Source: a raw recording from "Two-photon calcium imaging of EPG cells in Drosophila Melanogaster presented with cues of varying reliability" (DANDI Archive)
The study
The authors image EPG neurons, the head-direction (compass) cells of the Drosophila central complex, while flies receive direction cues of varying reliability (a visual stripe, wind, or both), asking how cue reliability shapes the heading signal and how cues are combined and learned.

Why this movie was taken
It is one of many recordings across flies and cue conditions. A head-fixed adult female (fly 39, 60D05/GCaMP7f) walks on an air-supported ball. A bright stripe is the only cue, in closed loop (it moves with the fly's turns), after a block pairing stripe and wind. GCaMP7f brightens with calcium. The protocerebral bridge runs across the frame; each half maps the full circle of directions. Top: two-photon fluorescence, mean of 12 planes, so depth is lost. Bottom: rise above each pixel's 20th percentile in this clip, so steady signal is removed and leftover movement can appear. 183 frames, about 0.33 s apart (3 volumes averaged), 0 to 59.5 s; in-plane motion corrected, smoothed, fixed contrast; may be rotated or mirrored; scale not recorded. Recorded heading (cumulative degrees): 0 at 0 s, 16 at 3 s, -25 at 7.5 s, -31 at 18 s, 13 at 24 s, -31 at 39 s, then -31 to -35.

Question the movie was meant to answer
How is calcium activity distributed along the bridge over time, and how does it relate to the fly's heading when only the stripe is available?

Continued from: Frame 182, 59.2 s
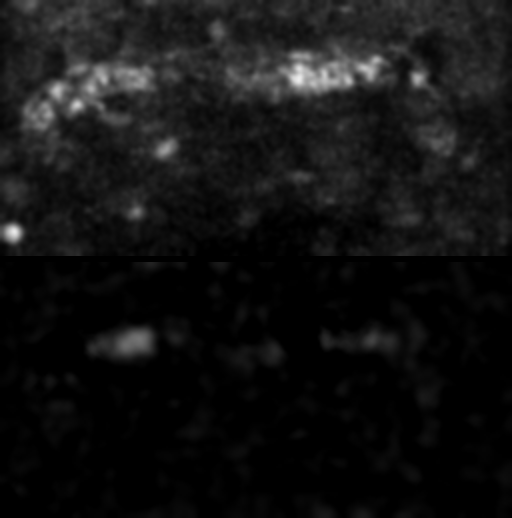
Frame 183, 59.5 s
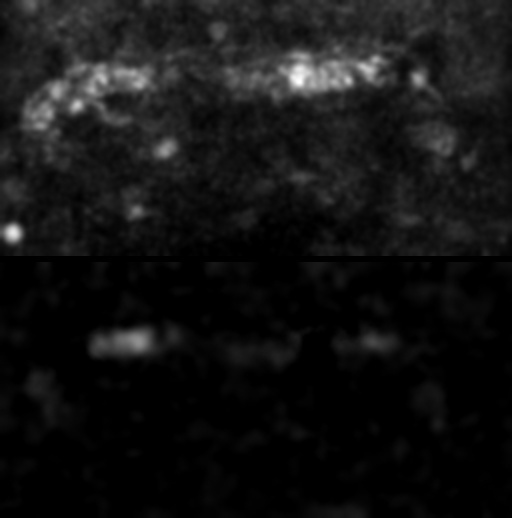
The EPG bump holds its new position through the last 0.33 s, with no shift beyond frame-to-frame flicker. One copy stays in the medial terminals of its half and its weaker partner near the outer terminals of the other, so recurrent excitation is probably sustaining the bump where it settled, about 3.9 s after these medial terminals came to dominate. Nothing pulls it back toward its 51.7 s place, although heading remains near -34°. Within this clip the stripe therefore assigns two different bump places to nearly the same heading; whether the earlier or the present one is the better anchored cannot be told.

The faint medial activity in the opposite half is more diffuse and barely above the noise, so it gives little evidence of wrap-around. That half's brightest raw fluorescence still lies medial to its above-baseline patch, so persistent activity there, or simply more indicator, could make the two copies look more unequal than they are.

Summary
EPG neurons hold the fly's heading as one activity bump on the ellipsoid-body ring, and their axons display it twice in the bridge. In other work, recurrent excitation and inhibition sustain the bump, self-motion signals push it and visual input anchors it. Here GCaMP7f shows two copies that mostly travel together, with activity at one far end of the bridge consistent with wrap-around (2.0 s). The bump shifts with a positive turn and returns by 4.2 s, swings by 7.8 s as heading falls to -25°, then spreads and falls nearly quiet by 14.4 s while heading is fixed at -21°. It re-forms within a second and moves to new terminals by 17.3 s. It jumps back within one 0.33 s step at 19.6 s, around a 29° turn, holds with turn-linked interruptions until about 33 s, and reaches a strong, compact state by 36.3 s. From about 37 s it loosens from heading, then wanders and weakens at nearly constant heading. It fades briefly at 47.7 s without leaving its place, and shifts to new terminals during a second fade at 53 to 56 s, staying there to 59.5 s. Falling walking drive probably explains the lulls: activity is about half as strong when heading is static as during turns, and other recordings in the dataset also dim when heading stops changing. Forward speed was not available.

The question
The movie answers partly. Calcium distribution is clear: usually two patches about half a bridge apart (0.0, 24.2, 36.3 s), sometimes broad or nearly absent (10.5, 14.4, 47.7 s). Until 39 s, bump position follows heading well: across samples every 1.5 s, the copies' positions correlate with heading at about 0.85 to 0.9 in magnitude, and the bump returns to similar places near 16° and 13° (3, 24 s) and near -25° to -31° (7.8, 18 s). The movement is larger than expected, however: a change of about 40° carries each copy across roughly a third to a half of its half-bridge, where one-to-one mapping predicts about a ninth. Later the link loosens: between 39 and 58.5 s heading stays at -31° to -35°, yet both copies wander over much of their earlier range. The stripe alone therefore does not hold the bump tightly when the fly barely turns. Only one clip of one fly in this condition was followed in detail, so the effect of cue reliability cannot be judged.

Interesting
1. The bump fades when the fly stops turning, and afterwards reappears either in place (47.7 to 48.1 s) or at new terminals reached by a handover during the fade (53 to 56 s). Position memory may survive as weak activity that is free to drift. The fading is well supported; its cause is a guess. Ball speed, raw per-glomerulus signals and a rotated stripe during lulls would test this.

2. The bump moves at different tempos: one step at 19.6 s, around a 29° turn, but about a second of overlapping activity around 35 to 36 s, when heading changes by 9°. Both accompany turns, so tempo may scale with turning speed, while slow movement without turning (38.6, 53 s) may be drift. Confidence is moderate for the difference, low for its cause. Faster imaging with full heading data, with and without PEN silencing, could separate them.

3. Three compact spots away from the bridge, probably somata, behave differently. The one farthest out follows the terminals active at positive headings with a lag of about 0.65 s (correlation near 0.9), as expected of a slow somatic signal from an EPG neuron in that population. The one nearest the bridge is often, but not reliably, bright when the bump passes through intermediate terminals, and the third changes slowly and ignores bump position. They may belong to different neurons labelled by the driver. Confidence is good for the first, low for the others. Tracing them in single planes, or photoactivating their neurites, would establish identity.

